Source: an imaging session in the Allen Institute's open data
# The rewards went on as the neuron's bursts grew rare: upper motor cortex in a brain-computer task that came loose

A mouse was paid in water for the activity of one neuron in its motor cortex. It collected 17 rewards in the first half of the session and 15 in the second, which looks like steady performance. But the neuron largely stopped bursting during trials. Most of the later rewards came from flicker in its measured brightness, riding on a small rise and crossing a threshold that had been lowered.

This accident shows what the surrounding circuit does without the bursts that are supposed to matter. The other neurons kept stepping through an orderly sequence around each reward. A cell that had burst together with the chosen neuron at rest fired on nearly every one of the last trials, although it did not control the water. And during three minutes without water, a cell typical of the resting animal came back on.

## The cells and the task

The neurons are excitatory cells about 125 micrometres deep in primary motor cortex, near the top of layer 2/3. Cells in this layer combine sensory and other long-range input, excite one another, and feed the deeper neurons that send commands to the brainstem and spinal cord. Here they carried GCaMP6s, a protein that brightens for a second or more after a cell fires. Twenty-two cells chosen by the experimenter were followed at 19 frames per second in a head-fixed male mouse about six months old, first for 3.5 minutes of rest and then for 66 trials lasting 16.5 minutes.

Each trial began with a water spout withdrawing and a tone sounding. Brightness above a threshold in one cell, the conditioned neuron, stepped the spout toward the mouth. Nine steps within ten seconds brought it to the drinking position, and a lick then released water. The mouse knew this part well, collecting the water a median of 0.11 seconds after the spout arrived. Only licks that touched the spout were recorded. The schedule also reserved about 2.5 seconds after each trial for blue light, though whether any reached the brain is unknown.

In published work with this task, mice usually learn within minutes. The conditioned neuron's activity roughly doubles by trial 40, while most of its neighbours change little (Daie and colleagues, 2026, preprint). This session went the other way.

Response sizes below are percentages above a cell's own baseline brightness. A cell counts as active when it is more than 75% above baseline. A burst is a rise of more than 100% that outlasts the flicker of single frames.

## The conditioned neuron's bursts stopped driving the reward

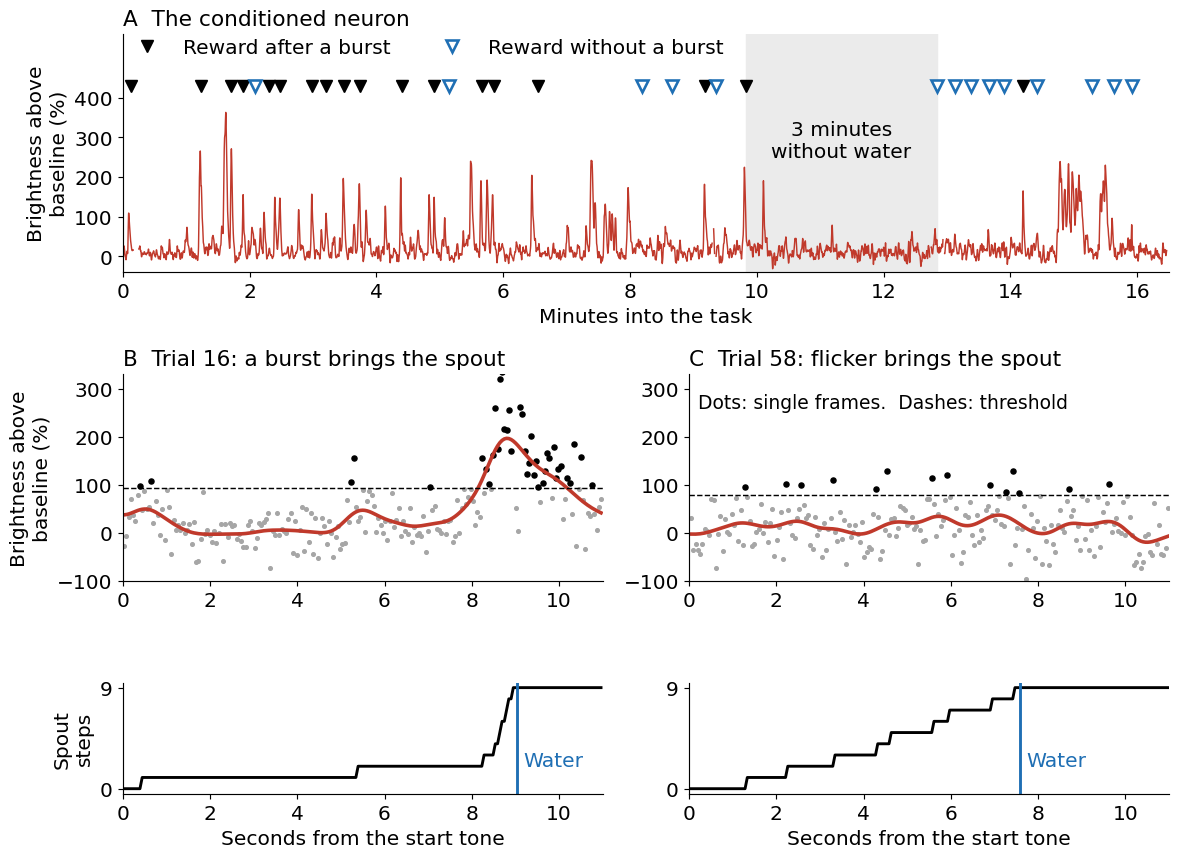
Early on, the neuron's bursts did drive the spout. It burst on 18 of the first 33 trials, and 15 of the 17 rewards in that half followed a burst. In the second half it burst on only 4 of 33 trials, and only 3 of 15 rewards followed a burst. Of the last ten rewards, one did. A more lenient definition of a burst raises that to three.

Even the early bursts showed no sign of being aimed at the task. They began at 4.2 per minute while they could move the spout, and also at 4.2 per minute between trials, leaving out time spent drinking. At rest the rate had been about 3 per minute. From the tenth minute, the neuron went 245 seconds without a single burst.

The spout kept moving because the threshold followed a fading, noisy signal down. Baseline brightness fell by about 40% across the cells, for reasons unknown, and the threshold was lowered in stages by about as much. Meanwhile the random frame-to-frame flicker of the conditioned neuron grew from 32% to 45% of its baseline. Single bright frames were enough to trigger steps. In the last ten rewarded trials, 81% of steps came while the cell was otherwise less than 50% above baseline, against 18% in the rewarded trials of the first half.

Flicker alone did not earn water, however. During a three-minute run of misses it gave only about three steps per trial, and that run ended within two trials of another cut in the threshold. Before the late burst-free rewards the cell also sat about 20 percentage points above its quietest level, which more than doubled the number of frames crossing a given threshold. That rise could reflect a few spikes, or the glow of surrounding axons and dendrites.

The cell had not been lost from view. Near the end it fired its two longest episodes of the task, about 17 and 7 seconds of high activity, reaching 240% above baseline. Both began between trials. Because a new trial waits for the cell to be quiet, the first episode stretched a pause of about 5 seconds to 28.

One possible reason for the failure is that the feedback carried too little information. When the spout advances with or without a burst, reward cannot easily single out the inputs that make the cell fire. One session cannot show that this was the cause, and the decline in bursting began before the final run of rewards.

## Its resting partner took up the trials

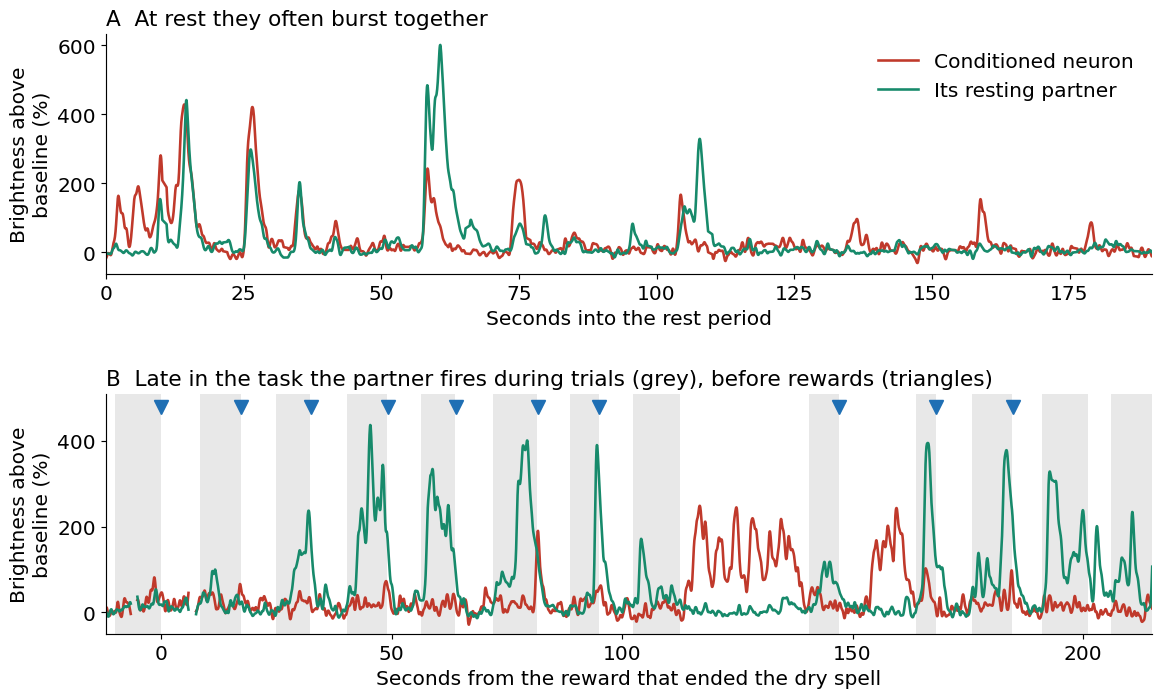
At rest, the conditioned neuron had a close partner. Their activity correlated at 0.59, one of the two highest values among 231 pairs, and five of the partner's seven bursts peaked within a second of one of its own. The other top pair linked the partner to a third cell that often joined them. The conditioned neuron and its partner were separate cells, since their frame-to-frame flicker was unrelated and each sometimes fired alone.

The pairing did not carry into the task. The correlation fell to 0.03, and only 1 of the partner's 33 bursts coincided with one in the conditioned neuron. It was already gone in the first 3.5 minutes, while the conditioned neuron was still lively. The task need not have broken it, because the shared bursts came mostly in the first minute of rest and both cells were nearly silent in its second half.

Then the partner changed. Through trials 4 to 55 it exceeded 200% on just 2 of 52 trials. From the third reward of the final run onward, it did so on 9 of 11. Its average level during the wait for the spout rose from 27% to 157%. It fired between the tone and the reward and stopped when drinking began. This is the pattern expected of a successfully trained neuron, but this cell did not control the spout.

It is tempting to call this a superstition: rewards that needed no burst reinforced whatever the mouse happened to be doing, and this cell took part in that act. That is a guess, and one fact argues against fresh learning. The partner also fired strongly on the first three trials of the day. It may belong to a habitual strategy that the mouse tried first, dropped, and resumed once rewards returned. In either case, the resting pair may have shared an input that the task did not use, though the evidence is only a handful of bursts.

## Rest and task recruited different cells

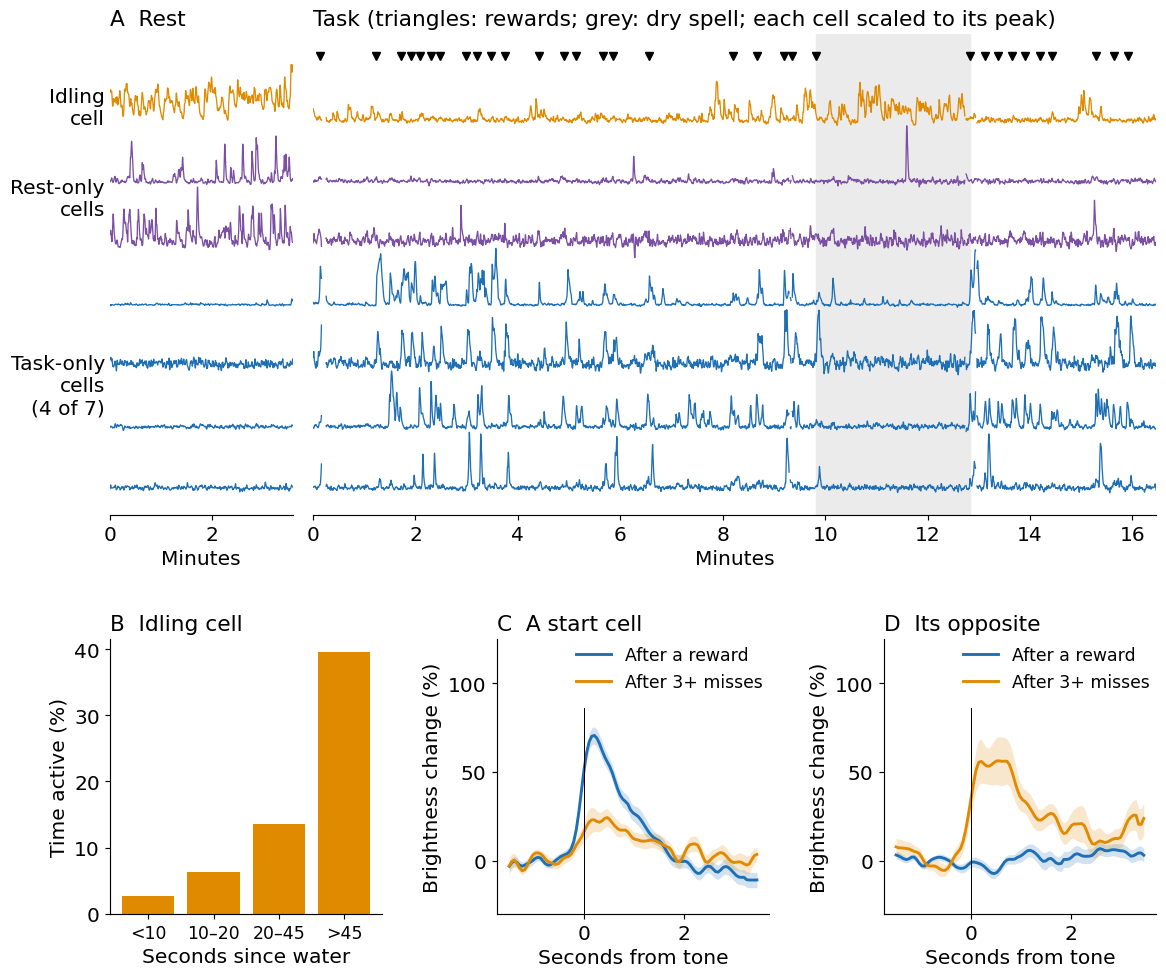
The lost pairing was part of a wider change. How much a cell fired at rest said almost nothing about how much it would fire in the task (rank correlation 0.11). Within either condition the ranking was stable, at 0.75 between the two halves of rest and 0.77 between the two halves of the task.

Seven of the 22 cells were active for less than 1% of the rest period but for 5 to 20% of the task. All seven fired around rewards. Two cells did the reverse, falling from 14% and 9% of the time at rest to 0.5% and 0.2%. Each still gave an occasional large signal during the task, so neither had simply slipped out of focus.

The pattern of which cells fired together changed as well. It was similar between halves of the task (0.72) and moderately so between halves of rest (0.39), but barely carried over from one to the other (0.16). No single rise and fall dominated the group. The average pair correlated at 0.05 during the task, and the strongest shared pattern held only 13% of the variation.

Much of this follows from the simple fact that a resting mouse does not drink. Leaving out the ten seconds around each reward raises the rank correlation between rest and task to 0.5. The silenced cells need a further explanation. In deeper motor cortex, the shift from quiet waking to movement lowers the firing of some neurons by damping their voltage fluctuations, while noradrenaline helps to drive others (Schiemann and colleagues, 2015). Something similar could operate in this upper layer.

## One cell idled when the water stopped

The most active cell at rest, on for 85% of the time, was quiet within seconds of the task starting. It was active for only 4% of the first 3.5 minutes. It then tended to return when rewards grew scarce. This idling cell was active 3% of the time in the ten seconds after water, 6% at 10 to 20 seconds, 14% at 20 to 45 seconds, and 40% after longer waits.

Much of the last figure comes from one dry spell of eleven straight misses, lasting 181 seconds. Without that spell the rise remains, but it tops out at 18%. Time in the session mattered too. The rise ran from 1% to only 7% in the first half, but from 5% to 33% in the second, even outside the dry spell, so tiredness or falling thirst may contribute.

During the spell the idling cell was on about half the time, while the conditioned neuron and its partner were nearly silent. It came and went, pausing several times for seven seconds or more, and once rewards resumed it stayed off for two minutes. Brain movement is an unlikely cause, because the imaged plane lay at the same depth as in an earlier stretch when the idling cell was off.

The cell may mark a disengaged state. The dry spell was not a full return to rest, however, since the two rest-only cells stayed almost silent. The circuit seems to have had at least three conditions: resting, engaged, and sitting through trials that no longer paid.

## The start of a trial reached different cells after success and failure

Three cells responded to the withdrawal of the spout and the tone. After a rewarded trial they rose by 48 to 61%. After three or more misses in a row they rose by only 17 to 28%. A fourth cell did the opposite. It ignored the start of a trial after a reward (−3%) but rose by 52% after a run of misses. These figures rest on 31 and 14 trials, nine of the latter from the dry spell. A single miss was enough for most of the switch, leaving the three cells at 2 to 32% and raising the fourth to 29%.

A general loss of arousal would be expected to weaken all four responses. Instead, which cells responded depended on how the last trial had ended. One possibility is that the fourth cell signals being roused from stillness, while the others take part in the movements of an animal that is already engaged.

There is a plainer rival. After a reward the spout starts at the mouth and has farther to retreat, so the sensory event itself differs. Among trials that followed misses, the effects of distance and of the number of failures could not be told apart. The reversal is clear, but it need not be a memory of the outcome.

## A sequence spanned each reward, with or without a burst

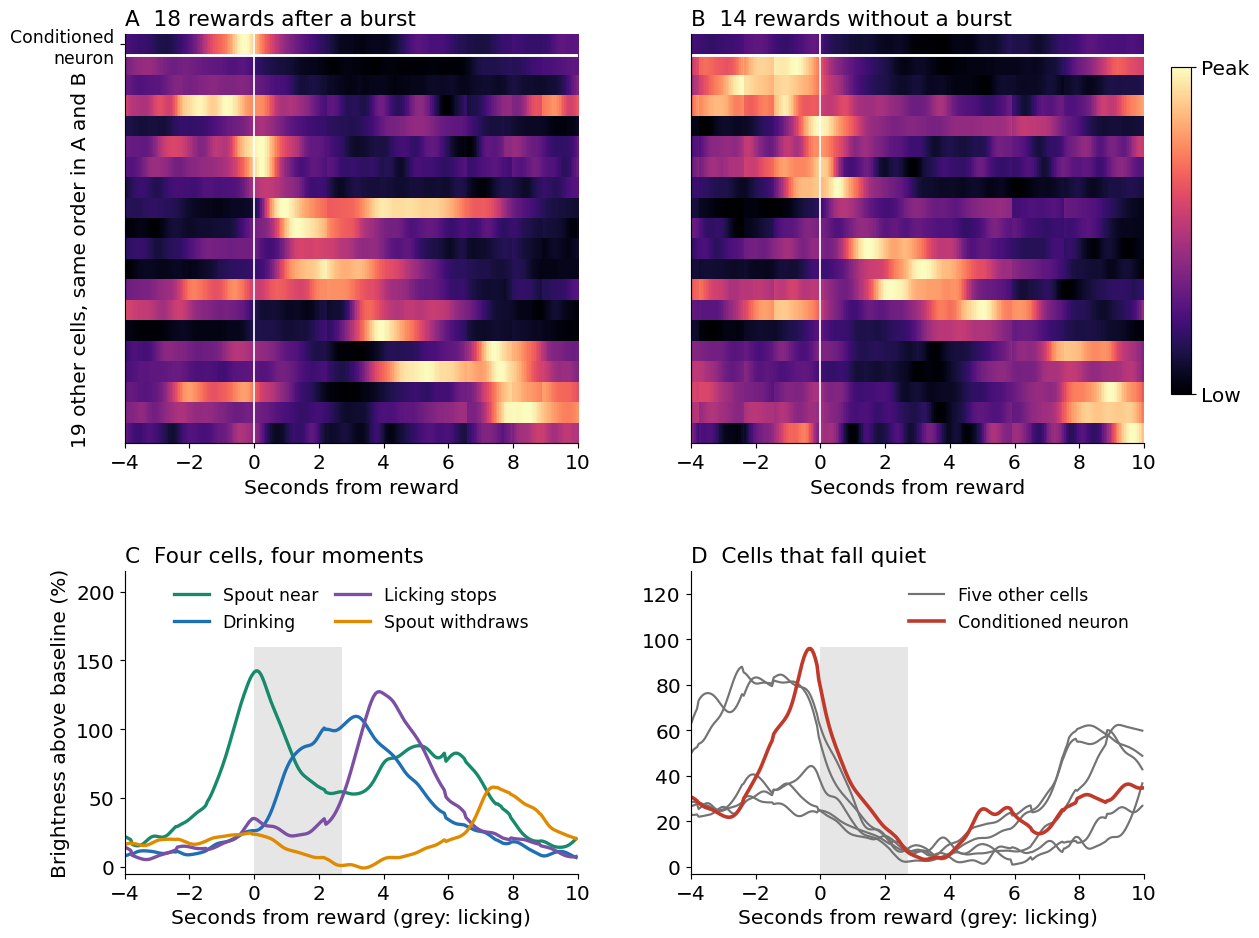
Twenty of the 22 cells changed their activity around reward more than they did around randomly shifted times. Their peaks were spread from about two seconds before the water to nine seconds after it, and their order held between alternate rewards (rank correlation 0.75). Several links in this sequence could be tied to particular events.

One cell signalled that the spout was near. It stayed at 9 to 16% while the spout was six steps along or fewer, and averaged 81% at seven or eight steps, even with no water and no touch of the tongue. On the two trials in which the spout stalled one step short, and the mouse just managed to lick it, the cell reached 180% and 330%. Whisker contact, preparing to lick or licks that fell short could drive it.

A second cell needed the drinking itself. It responded to 27 of the 32 rewards, peaked at about 110% three seconds after the water, and ignored those near misses.

A third fired as drinking ended, on about half of the rewards. Licking bouts lasted a median of 2.7 seconds, and this cell came on about a quarter of a second after the last lick. Its clear responses tended to come later when the bout ran longer (rank correlation 0.3 to 0.7, depending on where a bout is taken to end). It may therefore follow the behaviour more than a fixed delay. Last came the start cells, as the spout withdrew about seven seconds after the water.

The sequence did not need the conditioned neuron's burst. The pattern that the other cells showed on the 18 rewards with a burst was enough to tell the time on the 14 without one. It did so to within a second in 68% of moments, against 20% by chance. Most likely these cells are driven by a chain of sensations and movements, and the sequence is a record of that chain. Nothing here shows that each cell triggers the next.

The two sets of rewards were not identical. Their patterns correlated at 0.71, below the 0.85 expected from a random split. The strongest reward cell faded from 286% on the first ten rewards to 98% on the last ten, while another doubled from 44% to 87%. Licking barely changed, at 21 and 20 licks per reward. Because burst-free rewards came late, these shifts could reflect falling thirst, the slower approach of the spout, or the loss of control.

## Cells that were active during the wait fell quiet with drinking

While seven cells were raised two to five seconds after water, ten fell below their usual level. In four the dip was small enough to come from background glow or the equipment. The other six dropped from 28 to 80% above baseline just before reward to 7 to 10% afterwards. The blue-light window filled those same seconds, but the fall began before it opened. In the matching window after a miss the six averaged 14 to 25%, clearly higher in three of them, so neither that window nor the end of the trial explains the whole drop.

The six included the conditioned neuron and its partner. The conditioned neuron's high starting level is built in, since its activity brought the water. But a few seconds after a rewarded burst it sat at 12%, against 46% after an unrewarded one. None of its bursts began during 110 seconds of drinking, where four or five would be expected at its average rate.

The cells thus formed two loose groups that took turns, one active while the mouse waited and the other while it drank. Local inhibitory neurons recruited by drinking could enforce the alternation. The first group might also just lose its input when the mouse settles to drink. A calcium signal cannot separate the two. Either way, the conditioned neuron was falling quiet as the water was consumed, so any strengthening of its inputs by reward would probably have to act on a trace of activity just past.

## How far this reaches

These are 22 hand-picked cells in one mouse on one day, so the fractions are not a census of the layer. Their positions were not available, which leaves open whether similar cells lie close together. Licking was the only movement available for comparison, and any cell named here for a task event may really follow a paw, the whiskers or posture.

The signals include background glow. Measured brain displacement accounted for 3% of the variation in a typical cell and at most 18%, in the partner. Brief jolts when the spout withdrew could add to the start responses. The blue-light window was logged on 64 trials, and the cells dimmed by about 4% as it opened, too abruptly for a change in firing, so some equipment probably did switch. The mouse had also received an unidentified virus, and an intended manipulation cannot be excluded as a reason for the failure to learn.

What the session does show is that rewards, prompt licking and a well-ordered motor cortex can all persist after the neuron meant to control the task has largely stopped bursting during trials.

